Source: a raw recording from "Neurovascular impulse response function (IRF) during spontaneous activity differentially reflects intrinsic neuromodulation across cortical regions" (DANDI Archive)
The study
The authors use widefield imaging of dorsal cortex in awake, head-fixed mice to ask whether the coupling between spontaneous neuronal activity and haemodynamics depends on neuromodulation. Pupil, whisking and body movement track arousal.

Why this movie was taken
It is one of many resting-state recordings and was not chosen for what it shows; no stimulus is given. The male Thy1-jRGECO1a mouse has windows over both hemispheres, anterior up (the picture may be rotated or mirrored). Left: jRGECO1a, population neuronal calcium. Middle: GRAB-NE, norepinephrine. Right: total haemoglobin from reflectance (blood volume). All show the same field as change from each pixel's clip median; brighter is more. The clip covers 0 to 54 s, about 0.3 s per frame; middle and right panels have real data every 0.6 s, with interpolated frames between. Pupil averages peak at 12-14 s and 32-34 s; body movement is largest at 10-16 s, with other bouts. Data are smoothed and masked; fluorescence is corrected for haemoglobin, but vessel artefacts can remain, and motion and bleaching were not further corrected. Single cells are not resolved; scale is not recorded.

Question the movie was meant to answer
How do calcium, norepinephrine and blood volume vary across cortex at rest, and how do they relate to each other and to arousal?

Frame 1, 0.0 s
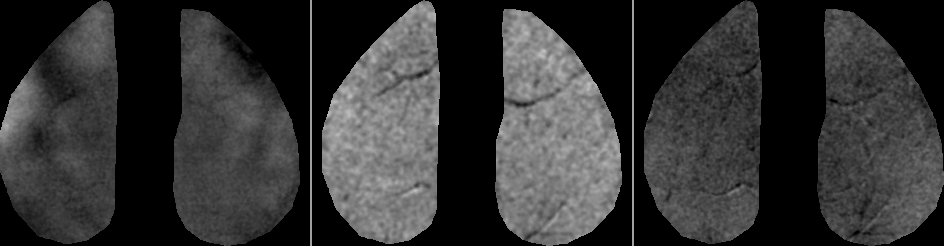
The dorsal cortex of this awake mouse couples three systems. Thy1-expressing neurons, mostly excitatory pyramidal cells, carry jRGECO1a, so each pixel pools calcium from many somata, dendrites and axons. Locus coeruleus axons release norepinephrine broadly across cortex, and GRAB-NE reports its extracellular level. Pial and penetrating arterioles set blood volume, read here as total haemoglobin. From other work, local activity dilates arterioles over about a second or more through neuronal and astrocytic signals, while norepinephrine can constrict them and also shifts cortical excitability. With no stimulus, spontaneous arousal changes will test whether blood volume follows calcium alone or calcium together with norepinephrine.

At the start, neuronal activity is local and asymmetric: calcium is raised along the lateral edge of one hemisphere, probably lateral sensorimotor cortex, beside patches of lower calcium, while the opposite hemisphere lacks a matching bright focus. Norepinephrine is nearly even across both hemispheres, as expected of a diffuse projection, and blood volume is also fairly even, with no rise matching the calcium focus. That focus may be too recent or too small to have recruited vessels, but one frame cannot show this. The thin lines in both these maps follow large vessels and probably reflect residual vessel or motion artefact rather than release.

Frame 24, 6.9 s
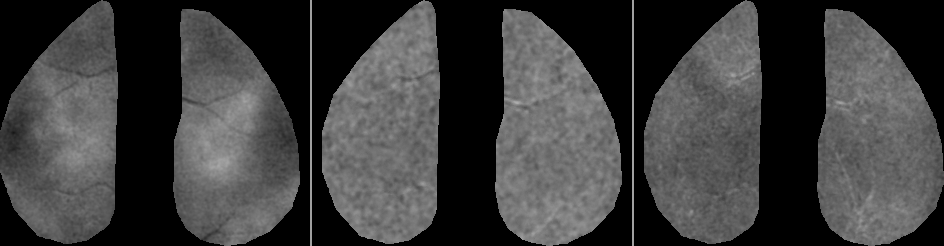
Cortical neurons are cycling through distinct activity patterns within about a second each, while norepinephrine and blood volume vary mostly as whole-cortex signals. By 3.6 s calcium was high along the lateral edge of both hemispheres, more broadly on the side that began active. The sides then diverged again: that lateral cortex sank at 4.2 s, and by 4.5 s it held a posterolateral focus while the opposite lateral cortex was deeply quiet, so pairing between hemispheres is intermittent. Now calcium is raised in medial and central cortex on both sides, probably limb sensorimotor to parietal areas, and low laterally. Callosal connections and shared thalamic input probably synchronise these matching regions.

Norepinephrine is slightly lower than at the start, but GRAB-NE swung by more than 1% in between, with a brief dip at 4.8 s, and shows no trend before the pupil's 12-14 s peak. Blood volume was low from about 3.0 to 4.8 s, jumped at 5.4 s, dipped and is rising broadly again. That rise could be a delayed vascular response to the earlier activity, but it has no lateral focus, so a global vascular oscillation is equally plausible. Vessel lines flipping between bright and dark support the earlier motion or vessel-artefact reading.

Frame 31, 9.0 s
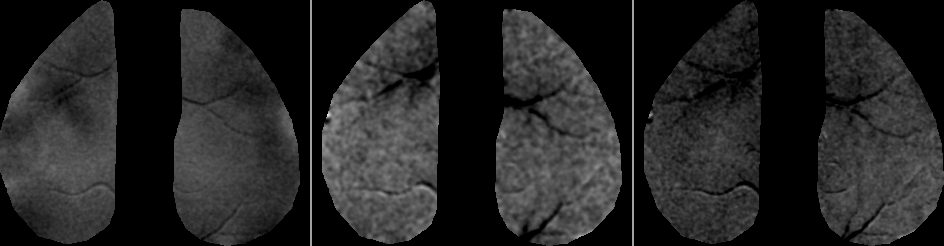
Cortical blood volume is now falling across both hemispheres, after a quieter spell in the neurons. The bilateral medial calcium activity faded within about 0.6 s, leaving a brief anterolateral focus at 7.5 s, much stronger in one hemisphere, probably frontal motor cortex. Calcium then stayed mostly low, with shifting lateral patches.

Total haemoglobin stayed raised until about 7.8 s, then dropped steadily to 9.0 s, most deeply in anterior cortex and along large surface vessels. Falling a second or so after calcium, it fits a delayed loss of neuronal dilation. However, its anterior, vessel-centred pattern does not match the lost medial activity, so arteriolar constriction or a pressure-driven emptying of surface vessels is also possible.

GRAB-NE fell with blood volume, by about 1% between vessels too, so this interval gives no support for noradrenergic constriction. A shared fall, matching dark vessels and paired bright and dark edges favour some tissue movement or incomplete haemoglobin correction, shortly before the main movement bout.

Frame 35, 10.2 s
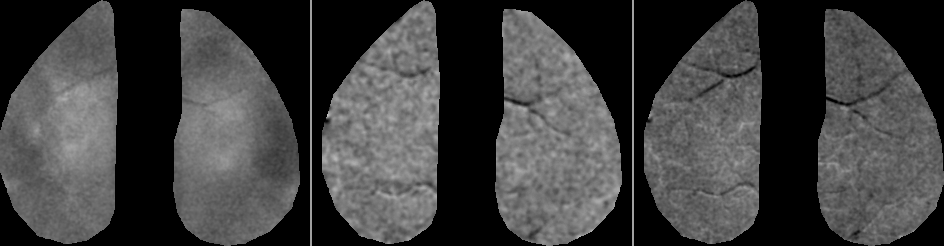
Cortical neurons have returned to the bilateral medial pattern seen at 6.9 s, but by alternation rather than a steady build-up. Medial calcium rose by 9.3 s while lateral cortex fell, then faded at 9.6 s as small lateral foci appeared in both hemispheres, perhaps whisker or face sensory cortex. It returned more strongly by 9.9 s, first more in one hemisphere, and is now bilateral, with one lateral focus persisting. Shared thalamic or callosal drive could pair the hemispheres; the onset of the movement bout may contribute limb-related activity.

Blood volume partly recovered by 9.6 s, too soon after the medial rise to be its usual vascular response. Fine vessels in central cortex now look brighter, possibly early arteriolar dilation, but slight tissue movement could do this too. Large vessels switched from dark to bright to dark within 1.2 s, so the vessel-centred part of the earlier fall was probably mostly motion, not constriction. GRAB-NE recovered by nearly 1% together with blood volume at 9.6 s and has since stayed near its clip median. A shared rebound again suggests motion, and there is no norepinephrine surge yet.

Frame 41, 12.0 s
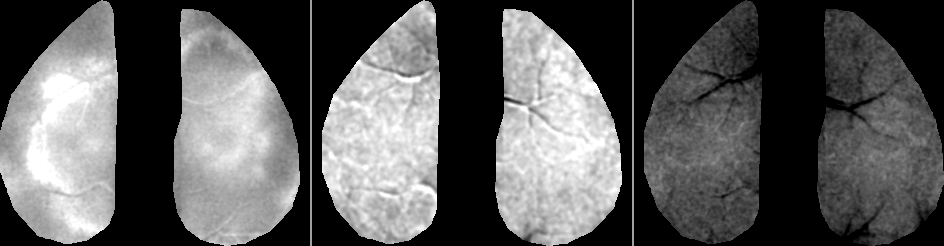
The animal is now entering an aroused, moving state: cortical neurons are strongly recruited and the norepinephrine signal shows its first clear rise, just as pupil size reaches its peak and during the main movement bout. At 10.5 s calcium rose centrally in both hemispheres, with a brighter lateral crescent in one, then gave way to a cortex-wide dip at 11.1 s. Activity returned on both sides by 11.4 s, and by 12.0 s the crescent was much brighter and continuous, with a weaker rise elsewhere. This is probably whisker and limb sensorimotor cortex, driven by asymmetric movement or whisking.

GRAB-NE was higher across both hemispheres by 11.4 s, before blood volume fell, and higher still by 12.0 s. Diffuse locus coeruleus release would fit. However, in a control mouse a mutant sensor designed not to respond to norepinephrine also brightens while blood volume falls, so the signal alone cannot establish release here.

Fine central vessels had already brightened by 11.4 s, about a second after the first calcium rise, fitting early arteriolar dilation. Blood volume then dropped everywhere by 12.0 s, deepest anteriorly and along large vessels, while central tissue kept its lead of about 0.7 uM over anterior and posterior cortex. Noradrenergic constriction could contribute, but so fast a global fall also suggests movement-related pressure or tissue motion overlying local dilation.

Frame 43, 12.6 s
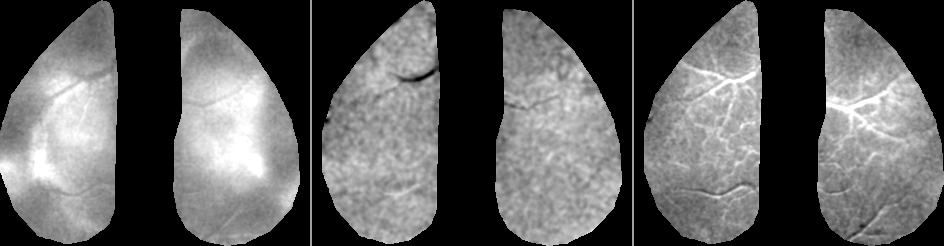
Cortical neurons in the second hemisphere have now been recruited as strongly as those in the first. By 12.3 s calcium surged across its central and lateral cortex, probably limb and whisker sensorimotor areas, while the opposite crescent persisted. By 12.6 s the brightest parts of both had shrunk slightly, with posterolateral foci on each side; anterior cortex is active too, but less. This lagged recruitment could reflect callosal spread or movement of the other side of the body.

Blood volume rebounded in both hemispheres, most in branching surface vessels. Fine, winding vessels in central cortex also brightened, so some arteriolar dilation driven by activity since about 10 s is plausible. However, a reversal within 0.6 s in both hemispheres is too fast for dilation alone and suggests pressure or motion.

GRAB-NE fell broadly, by about 1%, as haemoglobin rose. Reuptake and sensor unbinding may contribute, but these opposite swings suggest incomplete haemoglobin correction or movement, so the size of any norepinephrine release is uncertain.

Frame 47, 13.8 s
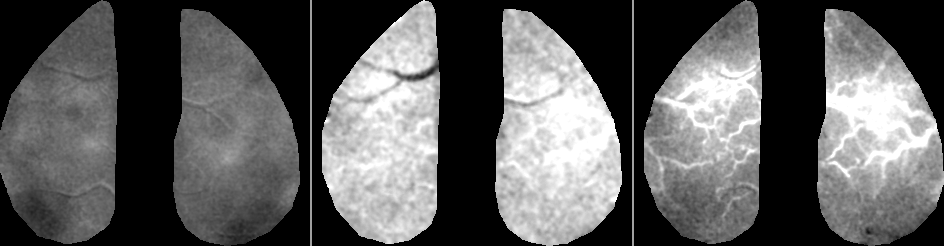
Cortical activation is now passing from neurons to vessels. Calcium surged again by 12.9 s across central cortex of both hemispheres, probably limb and whisker sensorimotor areas, then collapsed between 13.2 and 13.8 s. The fall extends beyond the blood-rich territory, so synchronous firing probably subsided and jRGECO1a unbound calcium.

Blood volume instead climbed steadily in fine branching vessels over that central territory, by nearly 2 uM since 12.6 s. The tissue between them dipped with the rest of cortex at 13.2 s, then filled. This lag and spatial match are the clearest sign so far of neurally driven arteriolar dilation, strengthening the tentative dilation reading at 12.6 s.

GRAB-NE rose in both hemispheres by 13.8 s, during the pupil peak, but most where blood volume is highest, and anterior blood volume jumped in the same interval. A mutant sensor in a control mouse likewise copies a filling territory. Diffuse locus coeruleus release may contribute, but haemoglobin error probably shapes much of this rise. Posterior blood volume rose little, where constriction or simply weaker activation could account for the difference.

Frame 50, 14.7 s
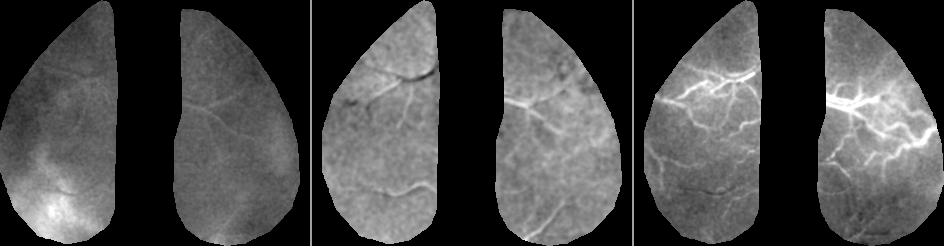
Neuronal activation has now jumped to posterior cortex of one hemisphere, probably visual and neighbouring association areas. Calcium appeared at its lateral edge by 14.1 s, then filled the posterior pole by 14.4 s, including the patch that was dimmest at 13.8 s, and extended forward by 14.7 s. The opposite hemisphere has no comparable activation, so local or thalamic input probably outweighs callosal pairing here; in other mice, monocular primary visual cortex is likewise less bilateral than most areas (PMC6510533). Blood volume over this focus is still low, as expected if arterioles lag neurons.

Over central cortex, haemoglobin is receding from the tissue between the branching vessels, more completely in the newly active hemisphere. This follows the earlier calcium collapse and fits waning neuronal dilation.

GRAB-NE fell by nearly 2% by 14.4 s, within one real sampling interval, as blood volume also fell. Reuptake and sensor unbinding may contribute, but so brief a peak suggests that motion or imperfect haemoglobin correction enlarged it.

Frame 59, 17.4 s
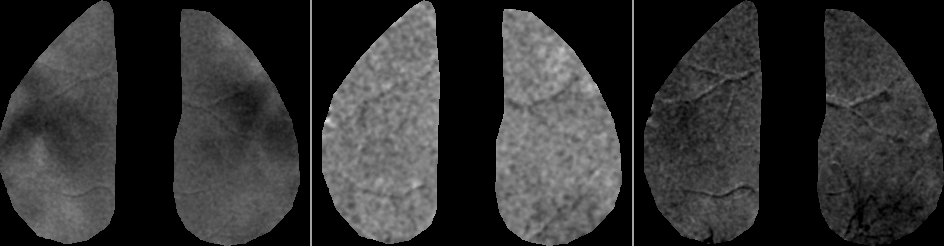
Cortex is leaving the movement-related state: neuronal activity has subsided, and blood volume has drained from the vessels that had filled. The posterior calcium focus persisted until about 15.9 s; from 15.3 s central and anterolateral sensorimotor cortex of both hemispheres flashed too. All had nearly gone by 16.5 s, and lateral cortex is now low on both sides, probably reflecting less synchronous input or more inhibition.

Blood volume beneath the former focus rose by nearly 1 uM by 15.6 s, about a second after the focus lit up, while the opposite posterior cortex and central cortex fell. This is clear local, delayed dilation.

GRAB-NE rose across both hemispheres from 15.6 s and stayed high through 16.8 s. Spanning several real samples, this fits diffuse locus coeruleus release better than the 13.8 s peak, although a mutant sensor can also stay raised for seconds.

Central branching vessels lost most of their extra blood by 15.6 s, as GRAB-NE was rising, so waning neuronal dilation probably began it. The deeper, cortex-wide fall at 17.4 s could include delayed noradrenergic constriction, but its abruptness and paired vessel edges implicate motion. GRAB-NE fell simultaneously, unlike its earlier opposite swings.

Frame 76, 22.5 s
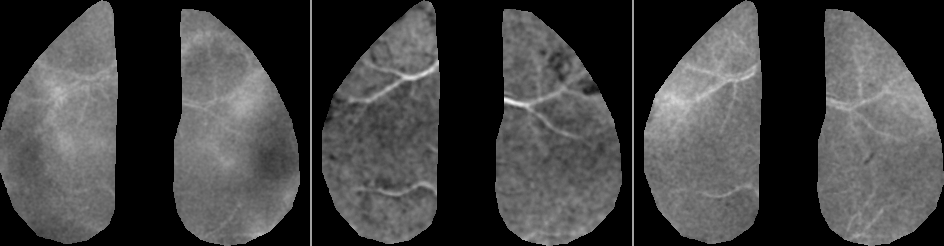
Cortical vessels are refilling, with the clearest rise over lateral cortex that had just been active. From 18.3 to 20.7 s, calcium flickered repeatedly in lateral and anterolateral cortex of both hemispheres, most persistently in one, and at 21.0 s it burst across anterolateral cortex on both sides, again stronger in that hemisphere. This is probably recurrent whisker or face sensorimotor activity, during another movement bout. In that hemisphere, a diffuse lateral rise in total haemoglobin appeared by 20.4 s, about a second after the first flickers, and strengthened by 21.6 s, 0.6 s after the large burst, when lateral calcium had fallen and activity had shifted medially. It remained at 22.5 s. This lag and spatial match, with blood volume rising in tissue between vessels, fit delayed arteriolar dilation driven by summed bursts. The opposite lateral cortex filled about half as much, matching its weaker activity.

Blood volume also recovered cortex-wide over several seconds, so a global vascular oscillation probably contributes. GRAB-NE fluctuated and ended lower between vessels. Waning noradrenergic constriction could assist refilling, but both signals fell at 21.0 s and rose together at 21.6 s, so their relation is not simply opposite. Vessel-shaped GRAB-NE signal again reflects motion or imperfect correction.

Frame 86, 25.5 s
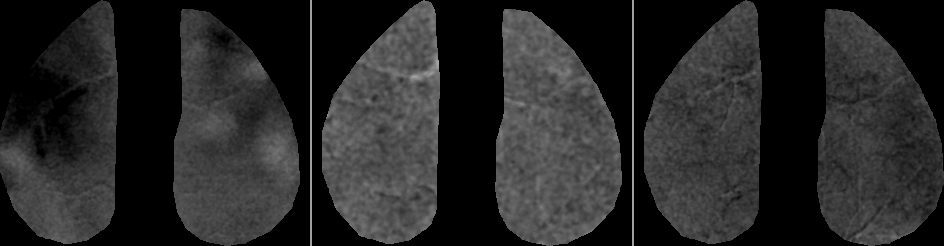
Cortical neurons have gone from broad medial activity to a deep, local silence with separate active foci around it. The medial calcium faded over about 1.5 s, with a brief lateral spot at 23.4 s. Low calcium then deepened laterally in one hemisphere and by 25.5 s filled its anterolateral and central sensorimotor cortex, probably through lost synchronous input or active inhibition. Posterolateral foci appeared on both sides, perhaps whisker or other sensory cortex; the opposite hemisphere also had medial and anterolateral foci and a milder trough. The trough has no matching blood-volume patch, so haemoglobin error is unlikely to explain it.

The lateral blood-volume rise faded by 23.4 s, about 2 s after its calcium fell, fitting waning dilation. Blood volume also fell cortex-wide, partly recovered, then fell again by 25.5 s, so global vascular changes dominate; foci at 25.5 s are too recent for a vascular response.

GRAB-NE rose only slightly between vessels by 24.0 s, then sank to about 1% below its clip median by 25.5 s, lower than at 22.5 s, while blood volume fell too. Noradrenergic constriction therefore gains no support; low norepinephrine in a quieter spell or a shared artefact fits better.

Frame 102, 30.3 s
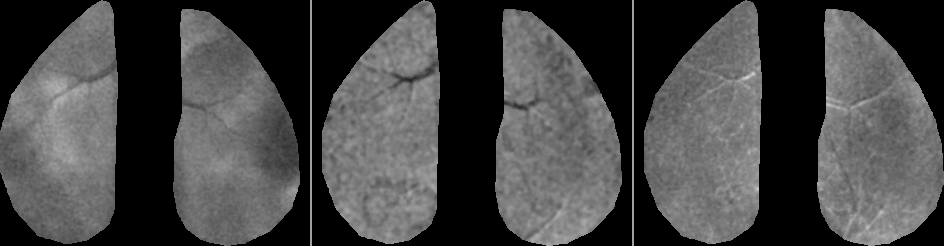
Cortical neurons have moved from widespread silence to renewed medial activation, and blood volume has refilled across cortex shortly afterwards. The calcium trough deepened to 26.4 s and spread into anterolateral cortex of the second hemisphere, then lifted from small central foci by 27.0 s. After a nearly even spell, a second trough formed in central and anterolateral cortex at 28.5-29.1 s, again deeper in one hemisphere, so neurons alternate between down and active phases. By 29.4 s calcium surged along medial cortex of both hemispheres while parts of lateral cortex stayed low, probably through shared thalamic or callosal drive. It is now strongest in central and anterolateral sensorimotor cortex of one hemisphere.

Total haemoglobin reached a deep low at 28.8 s and rose strongly by 30.3 s. The lag suits neurally driven dilation, but filling also covers quiet lateral cortex, so a global vascular change probably dominates.

GRAB-NE peaked evenly across both hemispheres at 27.6 s, when blood volume was also up, fell with it by more than 1% at 28.8 s, and both are higher now. They moved together rather than in opposition, which does not support noradrenergic constriction; shared arousal drive or movement artefact is more likely.

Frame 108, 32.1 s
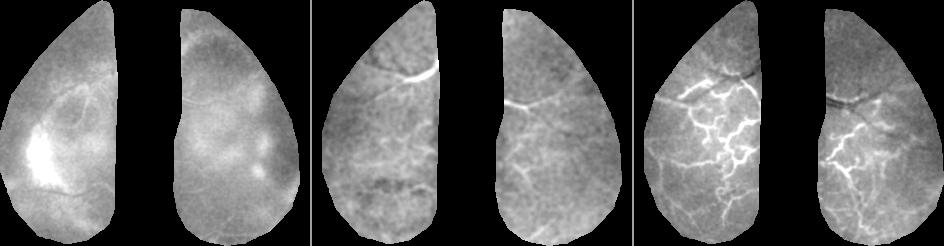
The animal is entering a second aroused state: sensorimotor neurons fire strongly and central arterioles fill soon after, as pupil size approaches its 32-34 s peak. Calcium peaked in central cortex of both hemispheres at 30.9 s, probably limb sensorimotor areas, then waned. A small lateral focus in one hemisphere brightened, dimmed, then expanded abruptly by 32.1 s, with weaker lateral foci opposite. This is probably whisker cortex, perhaps engaged by whisking.

Total haemoglobin fell broadly at 31.2 s, with large vessels darkening, probably partly through motion. Even so, blood volume over the most active central cortex gained steadily on the rest from 30.6 s, and branching vessels there filled strongly by 31.8 s, about a second after the calcium peak. This repeats the 13.8 s pattern, strengthening the case for local neurally driven dilation; the late lateral burst cannot yet account for it.

GRAB-NE was still near its clip median at 31.8 s, raised only over blood-rich medial and posterior cortex, and is just beginning to rise more broadly. A rise that follows vessel territory cannot be read as release yet. Anterior blood volume stays lower, where activation is also weaker.

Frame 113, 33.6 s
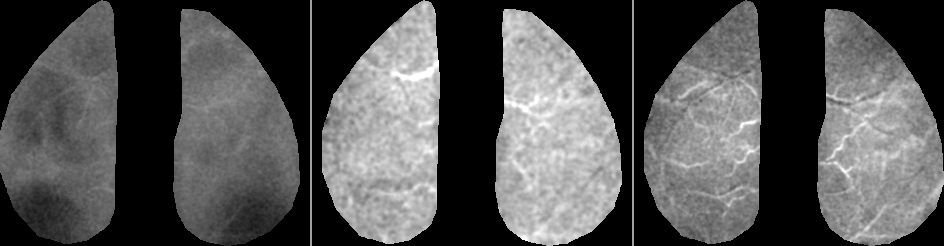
Cortical neurons have fallen abruptly from sensorimotor activation into bilateral quiet while norepinephrine signal stays high, during the second pupil peak. The lateral calcium focus shrank by 32.7 s, then rebrightened along its posterior edge at 33.0 s as central and lateral cortex surged in the opposite hemisphere. Both collapsed within about 0.6 s. Matching posterior patches, probably visual cortex, are now the lowest, perhaps through shared loss of thalamic drive or inhibition. Blood volume has no closely matching patches, so haemoglobin error is an unlikely cause.

GRAB-NE peaked across both hemispheres at 33.0 s and remains about 1.3% up, including anterior cortex, where blood volume is lower. This fits diffuse locus coeruleus release better than the brief 13.8 s peak did, although a mutant sensor can show rises this large and long.

Central vessels and the tissue between them lost blood volume after 32.4 s, more in the hemisphere of the lateral burst, fitting waning dilation after the 30.9 s calcium peak. The lateral burst itself had gained only a modest local excess, about 0.6 uM at 32.4 s, already fading. In the opposite hemisphere, the surging territory kept its extra blood to 33.6 s, as delayed dilation predicts despite the high GRAB-NE signal.

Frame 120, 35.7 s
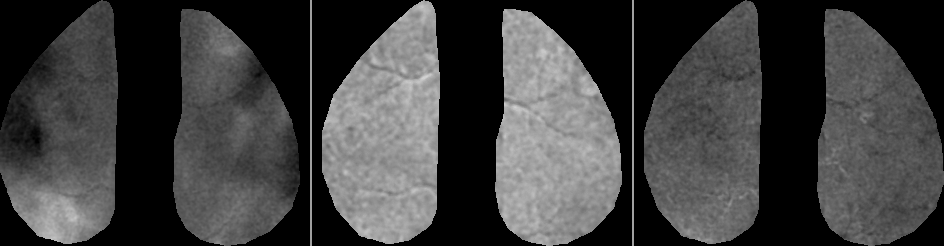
Cortical vessels are draining while the norepinephrine signal remains raised, as neurons in one hemisphere alternate between lateral and posterior networks. A small lateral calcium spot flickered at 33.9 s. The posterior pole, probably visual cortex, lit up by 34.5 s, went quiet by 35.1 s as lateral foci rose on both sides, then returned by 35.7 s as the lateral cortex of that hemisphere fell deeply. Competing thalamic input or inhibition between networks could produce this. The opposite posterior cortex responds much less, recalling the one-sided activation after the first pupil peak.

Total haemoglobin fell over about 2 s, emptying the central branching vessels, as waning dilation predicts. Posterior cortex of the active hemisphere went the other way, from about 0.6 uM below the cortex median at 34.2 s to 0.7 uM above it at 35.4 s, roughly a second after its neurons lit up. This repeats the first posterior event and shows that local dilation can still occur while GRAB-NE is raised. A global vascular decrease, perhaps partly noradrenergic, may underlie the rest.

GRAB-NE declined only modestly, also between vessels. Because it did not rise as haemoglobin fell, opposing correction error is a less likely explanation for the sustained signal; the thin vessel lines still indicate some motion.

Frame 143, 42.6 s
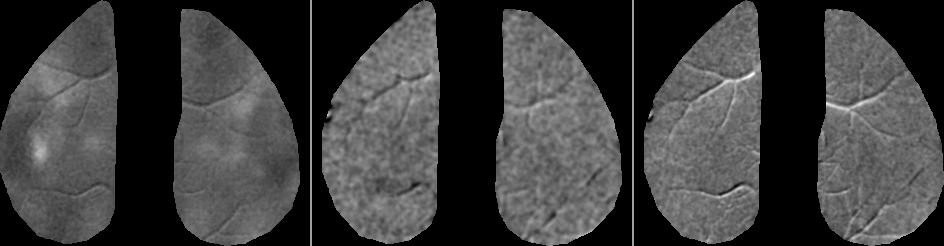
Norepinephrine signal is subsiding after the second pupil peak, while cortical neurons move from lateral to central activity, then to near silence and small foci. GRAB-NE was still somewhat raised to 37.8 s, fell below its clip median by 39.0 s, then swung up at 40.2 s and 41.4 s and down to -1% at 42.0 s. The slow decline fits waning locus coeruleus release with reuptake; the late swings are too abrupt and shared with blood volume to be read as release.

By 36.9 s calcium was strong along lateral cortex of both hemispheres; at 37.8 s it switched, with lateral cortex low and central and posterior cortex active. Total haemoglobin rose diffusely by 38.4 s, including lateral and anterior cortex, so delayed dilation after the lateral burst is plausible within a global rise. The modest central activity was followed by at most weak central filling to 40.2 s, so local coupling was inconsistent.

Calcium sank deeply by 41.4 s, and blood volume reached its low at 42.0 s. A compact lateral focus, perhaps whisker cortex, has since lit up in one hemisphere, with weaker foci in both. The sudden vessel brightening cannot be read as dilation alone: sharp vessel edges in all three maps indicate tissue movement.

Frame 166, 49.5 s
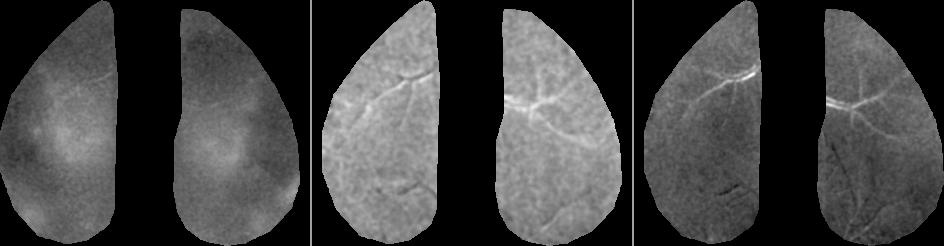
Norepinephrine signal and blood volume are recovering together as cortical neurons move from lateral foci into synchronous central activation. GRAB-NE was about 0.9% low at 44.4-45.0 s, returned to its clip median at 46.2 s, sank again to -1.1% at 47.4 s, then rose by about 1.6% to now. The rise fills tissue between vessels and coincides with a movement bout at 48-50 s but no pupil peak, so diffuse locus coeruleus release with movement is plausible; bright vessel lines still indicate residual artefact.

Calcium sank in lateral cortex of one hemisphere by 45.0 s, where a compact focus, probably whisker cortex, reappeared at 46.2 s. Lateral foci then flickered on both sides before central sensorimotor cortex became active bilaterally by 49.5 s, probably through shared thalamic or callosal drive.

Total haemoglobin fell by 44.4 s, rebounded at 46.2 s, fell to its low at 47.4 s and has recovered since, each time in step with GRAB-NE. Constriction by norepinephrine would predict the opposite, so shared arousal drive or a common artefact is more likely. Refilling is strongest anteriorly and in large vessels; central tissue lags, probably because its activation is too recent for dilation.

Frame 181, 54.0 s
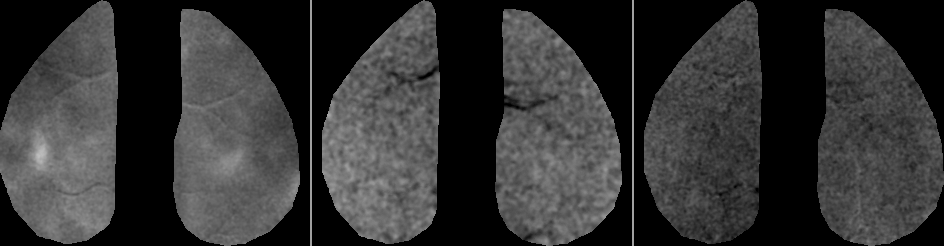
Norepinephrine signal has dropped after several seconds at a high level, while cortical neurons pass through bilateral silence into compact foci. GRAB-NE stayed raised through 52.8 s, then fell by about 1.5% across both hemispheres by 53.4 s, including between vessels. Waning locus coeruleus release with reuptake may contribute, but blood volume fell in the same interval, so a shared motion or correction artefact probably enlarged the drop.

Central calcium peaked around 50.1 s, when a lateral crescent also lit in one hemisphere, and faded by 51.0 s. Matching central-to-lateral troughs formed at 51.6 s, probably through shared loss of input or inhibition. One hemisphere then lit a small focus at 52.5 s; by 54.0 s the matching region opposite, locally quiet before, became brightest, perhaps in whisker cortex.

Total haemoglobin rose at 50.4 s, about a second after central activation began, but the local excess was clear only in the hemisphere without the crescent. It then fell by 51.0 s while GRAB-NE stayed high, and recovered briefly at 52.8 s. Constriction or waning dilation could explain the first fall, but blood volume fell again when GRAB-NE dropped. Neither signal alone predicts blood volume here.

